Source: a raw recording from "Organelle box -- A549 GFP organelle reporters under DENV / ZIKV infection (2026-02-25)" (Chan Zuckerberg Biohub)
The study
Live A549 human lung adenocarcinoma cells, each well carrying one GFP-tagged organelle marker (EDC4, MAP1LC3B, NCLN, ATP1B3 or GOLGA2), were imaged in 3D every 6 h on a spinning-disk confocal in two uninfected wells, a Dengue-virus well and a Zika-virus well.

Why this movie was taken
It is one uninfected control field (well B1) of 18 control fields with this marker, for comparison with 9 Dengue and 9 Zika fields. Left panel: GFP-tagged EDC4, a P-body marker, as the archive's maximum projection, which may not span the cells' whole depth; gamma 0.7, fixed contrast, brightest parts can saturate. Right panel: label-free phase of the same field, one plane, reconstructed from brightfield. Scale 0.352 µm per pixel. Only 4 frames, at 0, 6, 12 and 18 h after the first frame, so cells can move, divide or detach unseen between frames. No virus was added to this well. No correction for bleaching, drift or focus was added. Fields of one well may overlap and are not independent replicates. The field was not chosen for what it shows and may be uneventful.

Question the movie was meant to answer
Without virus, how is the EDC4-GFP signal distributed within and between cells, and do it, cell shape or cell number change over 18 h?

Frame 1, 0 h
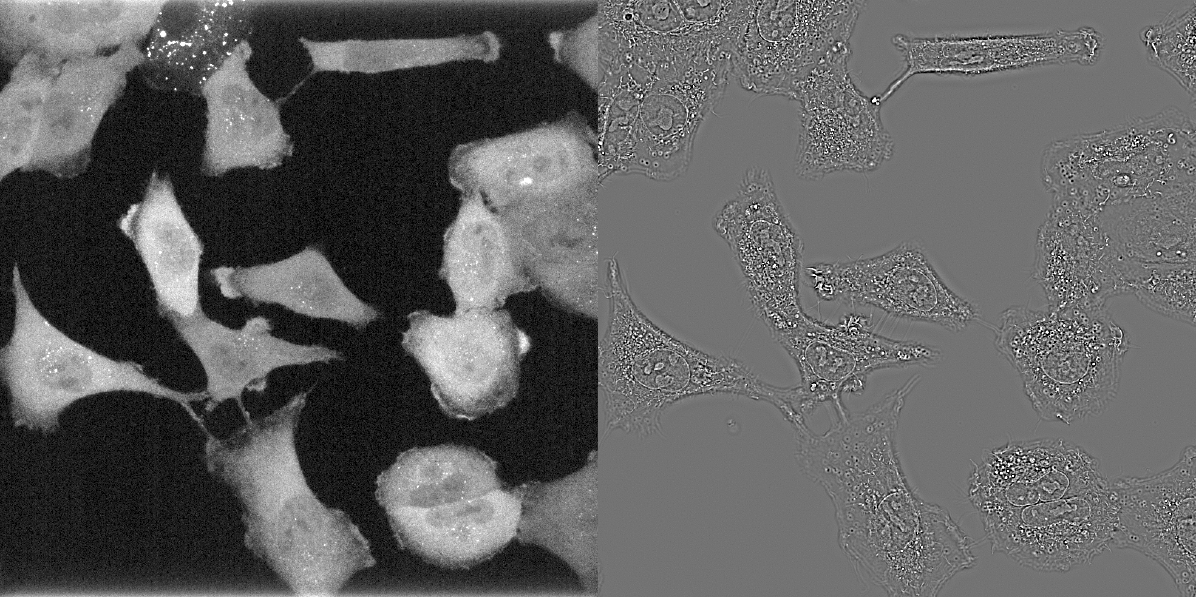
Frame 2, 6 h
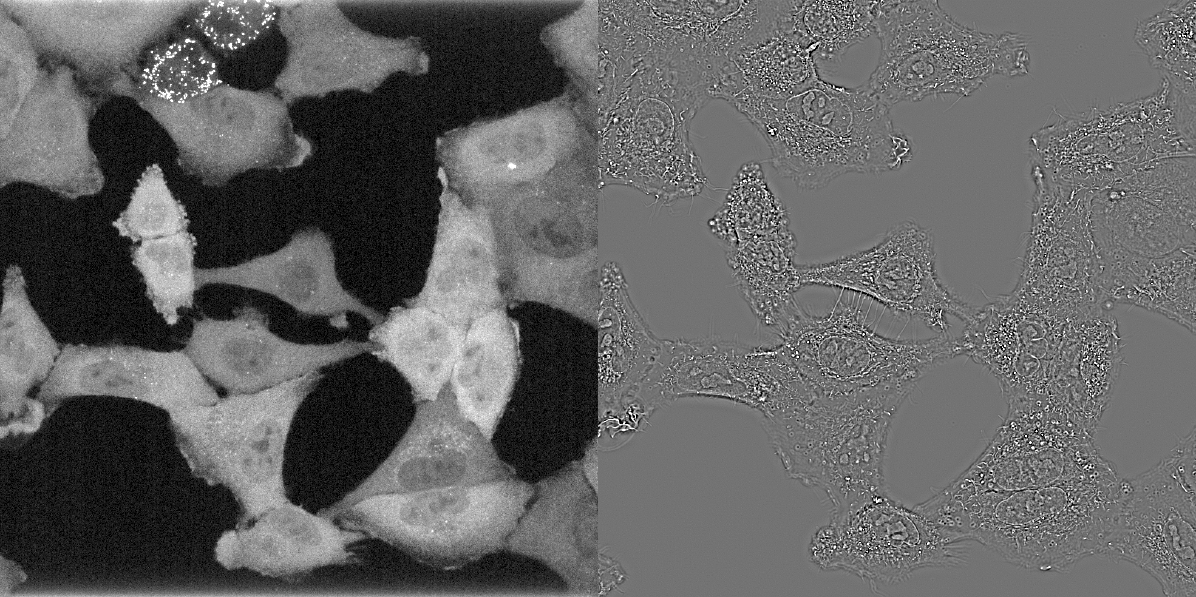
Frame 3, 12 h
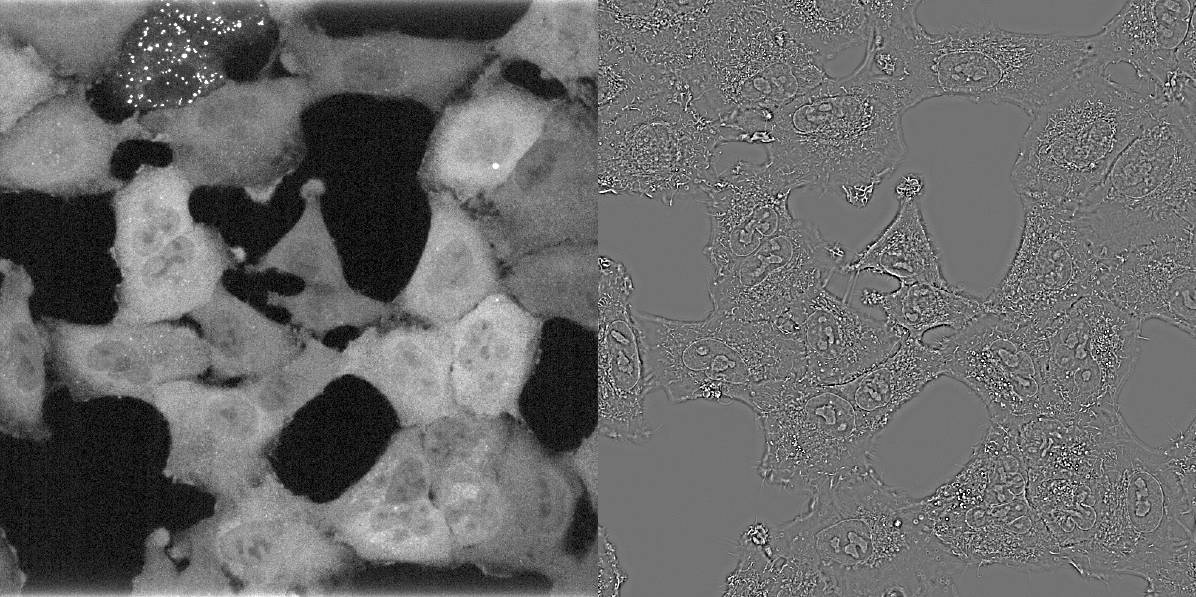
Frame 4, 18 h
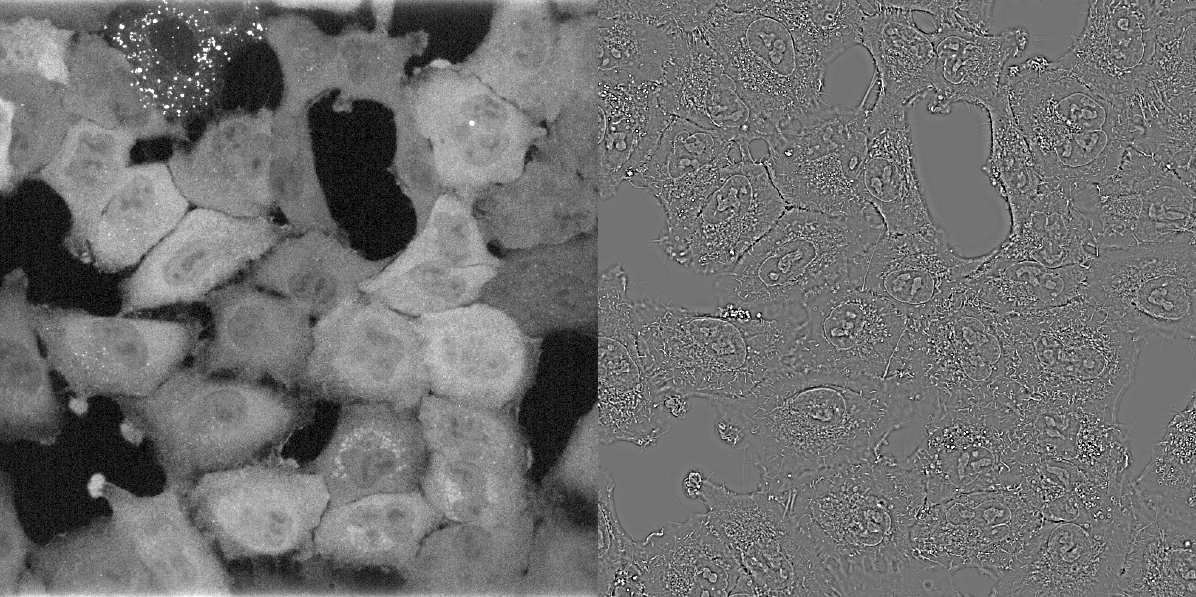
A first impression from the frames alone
The rare punctate cell looks like the textbook EDC4 pattern, so the dispersed majority may be the anomaly. In all four frames one or two upper-edge cells hold many bright, discrete EDC4-GFP puncta over the dimmest cytoplasm in the field. Almost every other cell is brighter and mostly diffuse. Native EDC4 is usually described as concentrated in P-bodies, so the minority cell resembles the expected pattern better than the majority does. One guess is that the population is mixed. Most cells may carry a truncated, cleaved, overexpressed or poorly assembling fusion, while a few carry full-length tagged EDC4 at a low level. Alternatively, the punctate cells may be in a translationally repressed state. If the tag is the cause, the diffuse signal would be a poor P-body readout in the infected wells as well.

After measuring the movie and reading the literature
Rare cells show a different EDC4-GFP pattern
At one place in each of 2 of 6 fields of human lung cells made to light up P-bodies (RNA-storage granules), one or two cells show many bright granules, while the other cells glow evenly with only faint ones; why they differ is untested.

What cannot be tested here comes first: no antibody stain, blot or construct record exists for these cells, so the cause of the pattern is inferred. What is seen is a rare cell pattern at one place in each of 2 of 6 fields.

P-bodies are cytoplasmic granules of stored or decaying mRNA, and EDC4 is one of their scaffold proteins. By antibody, endogenous EDC4 forms cytoplasmic dots (PMC9987799; PMC13586276). In this uninfected field most A549 cells instead glow evenly, with faint dots. One or two upper-edge cells, of about 19 in view at 0 h, hold many bright dots over dim cytoplasm in all four frames.

The difference is large for the brightest dots: 20-57 per frame in the patch, one or two in the rest of the field. A cell-sized disc in the patch holds 13-24 strong dots; nowhere outside the two patches in six movies does one hold more than 7. The dim background is less special: it lies near the lowest 5% of the field, where thin cell edges also fall. One cell in a Zika field looks intermediate.

The second patch is in a Dengue well. At 12 h a round cell with retraction fibres occupies the site, and dots fall from 47 to 11, then return to 51. P-bodies disperse in mitosis (PMC3534667). If this is one dividing cell, the dots are reversible and not permanent aggregates. Against this, total signal at the site halves at 12 h, and 6 h gaps leave identity unproven. With its dots dispersed, the cell reads 268, against 414 and 738 for two other round cells, which hints at less GFP overall.

The first reader's account needs tempering. The majority also has puncta, fewer at 18 h than at 0 h in all four control fields. The rare cells exceed the textbook number, about 7 per U2OS cell. Majority nuclei look filled with GFP by eye, but neither nuclear measurement separates the classes.

A mixed reporter population is the likeliest reading (about 0.55), including a stray or swapped line. A long-lived cell state remains open (0.25). A truncated tag is not required for a diffuse signal: full-length GFP-EDC4 spreads when LSm14a is depleted. The maximum projection can exaggerate haze and lay cytoplasm over nuclei, but cannot single out one cell among neighbours.

The mosaic in this line was not found in print; P-body dispersal in mitosis is known. Until cells are stained, diffuse EDC4-GFP in these six fields should be read with caution.

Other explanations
1. One genotype, different physiological state (translational repression, stress, cell cycle). About 0.25. For: P-body number varies with cell cycle (PMC3534667); one intermediate-looking cell in ZIKV_8; majority puncta also vary with time. Against: pattern persists over 18 h beside ordinary neighbours, and after a probable mitosis; that paper found no memory of P-body number across division. Not testable further without translation or P-body markers.

2. Loss of a P-body scaffold in the majority. About 0.05. Full-length GFP-EDC4 spreads through the cytoplasm in LSm14a-depleted cells (PMC9987799), so a diffuse signal need not mean a truncated tag. Against: unlikely in most cells of a line; the majority still has puncta.

3. Swap or mixing with another GFP line of the experiment (counted inside the mixed-population 0.55). About 0.15. The majority's nuclear and cytoplasmic glow with small perinuclear dots could also suit an LC3-type reporter, or the rare cells may be strays; LC3 dots may also fall in mitosis. No movie of another marker was available.

4. Permanent aggregates or autofluorescent bodies. About 0.08. Against: many dots in a spread cell with a normal phase nucleus; near-disappearance and return at the DENV_7 site, if that is one cell.

5. Imaging or projection artefact. About 0.02 for the existence of the class. A maximum projection favours diffuse haze over faint dots, lays cytoplasm over nuclei, and may miss depth, so it can exaggerate how diffuse the majority looks and distort nuclear ratios and totals. It cannot select one cell among neighbours in the same frame. Remaining 0.05: something else.

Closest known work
Nearest: PMC3534667 (opened), U2OS cells. P-bodies marked by GFP-Dcp1a and by antibodies including Hedls (another name for EDC4) disperse in mitosis and re-form; 7±3 per cell in S/G2; no memory of number between mother and daughters. Same: dispersal in a mitotic-looking cell. Differs: no two kinds of reporter cell. The patch here has 59-116 detected spots over one or two cells, so 'textbook' fits only partly. Left as new: the two-pattern mosaic in this EDC4-GFP A549 line.

PMC9987799 (opened): transfected EDC4 fragments and LSm14a or DDX6 depletion. Endogenous EDC4 sits in cytoplasmic dots; full-length GFP-EDC4 spreads through the cytoplasm when LSm14a is depleted; EDC4(630-1437) still makes dots. Same: GFP-EDC4 can be punctate or diffuse. Differs: imposed by siRNA or mutation. Loss of the N-terminus alone does not make it diffuse.

PMC13586276 (opened): HeLa, endogenous EDC4 in P-body granules by antibody; GFP alone diffuse within the nucleus. Supports the expected punctate pattern; no A549 mosaic.

PMC11098740 (opened): pooled endogenous tagging, clones told apart by localisation and intensity. Related as mixed clones; no EDC4 or P-body passage was returned.

PMC13622259 (abstract only): LC3 has a substantial nuclear pool; a lead for rival 3 only.

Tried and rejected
Nuclear/cytoplasmic ratio and nucleolar contrast: neither separates the classes numerically. Noise-threshold spot count let cell edges in; repeated with edges removed and an inverted-image control, then per cell-sized disc. My first claim that no intermediate cells exist was not measured per cell; the disc test found one intermediate-looking cell in ZIKV_8, so it was dropped. 'Little overlap' of single spot amplitudes was also dropped. Disc puncta fraction is confounded by thin edges and a blob. Equal GFP merely redistributed: patch means are floors because of saturation; the round-cell comparison suggests less GFP but rests on one rare cell. Virus as a required cause: rejected, as the class is in an uninfected well. The other control fields and other marker lines were not available.

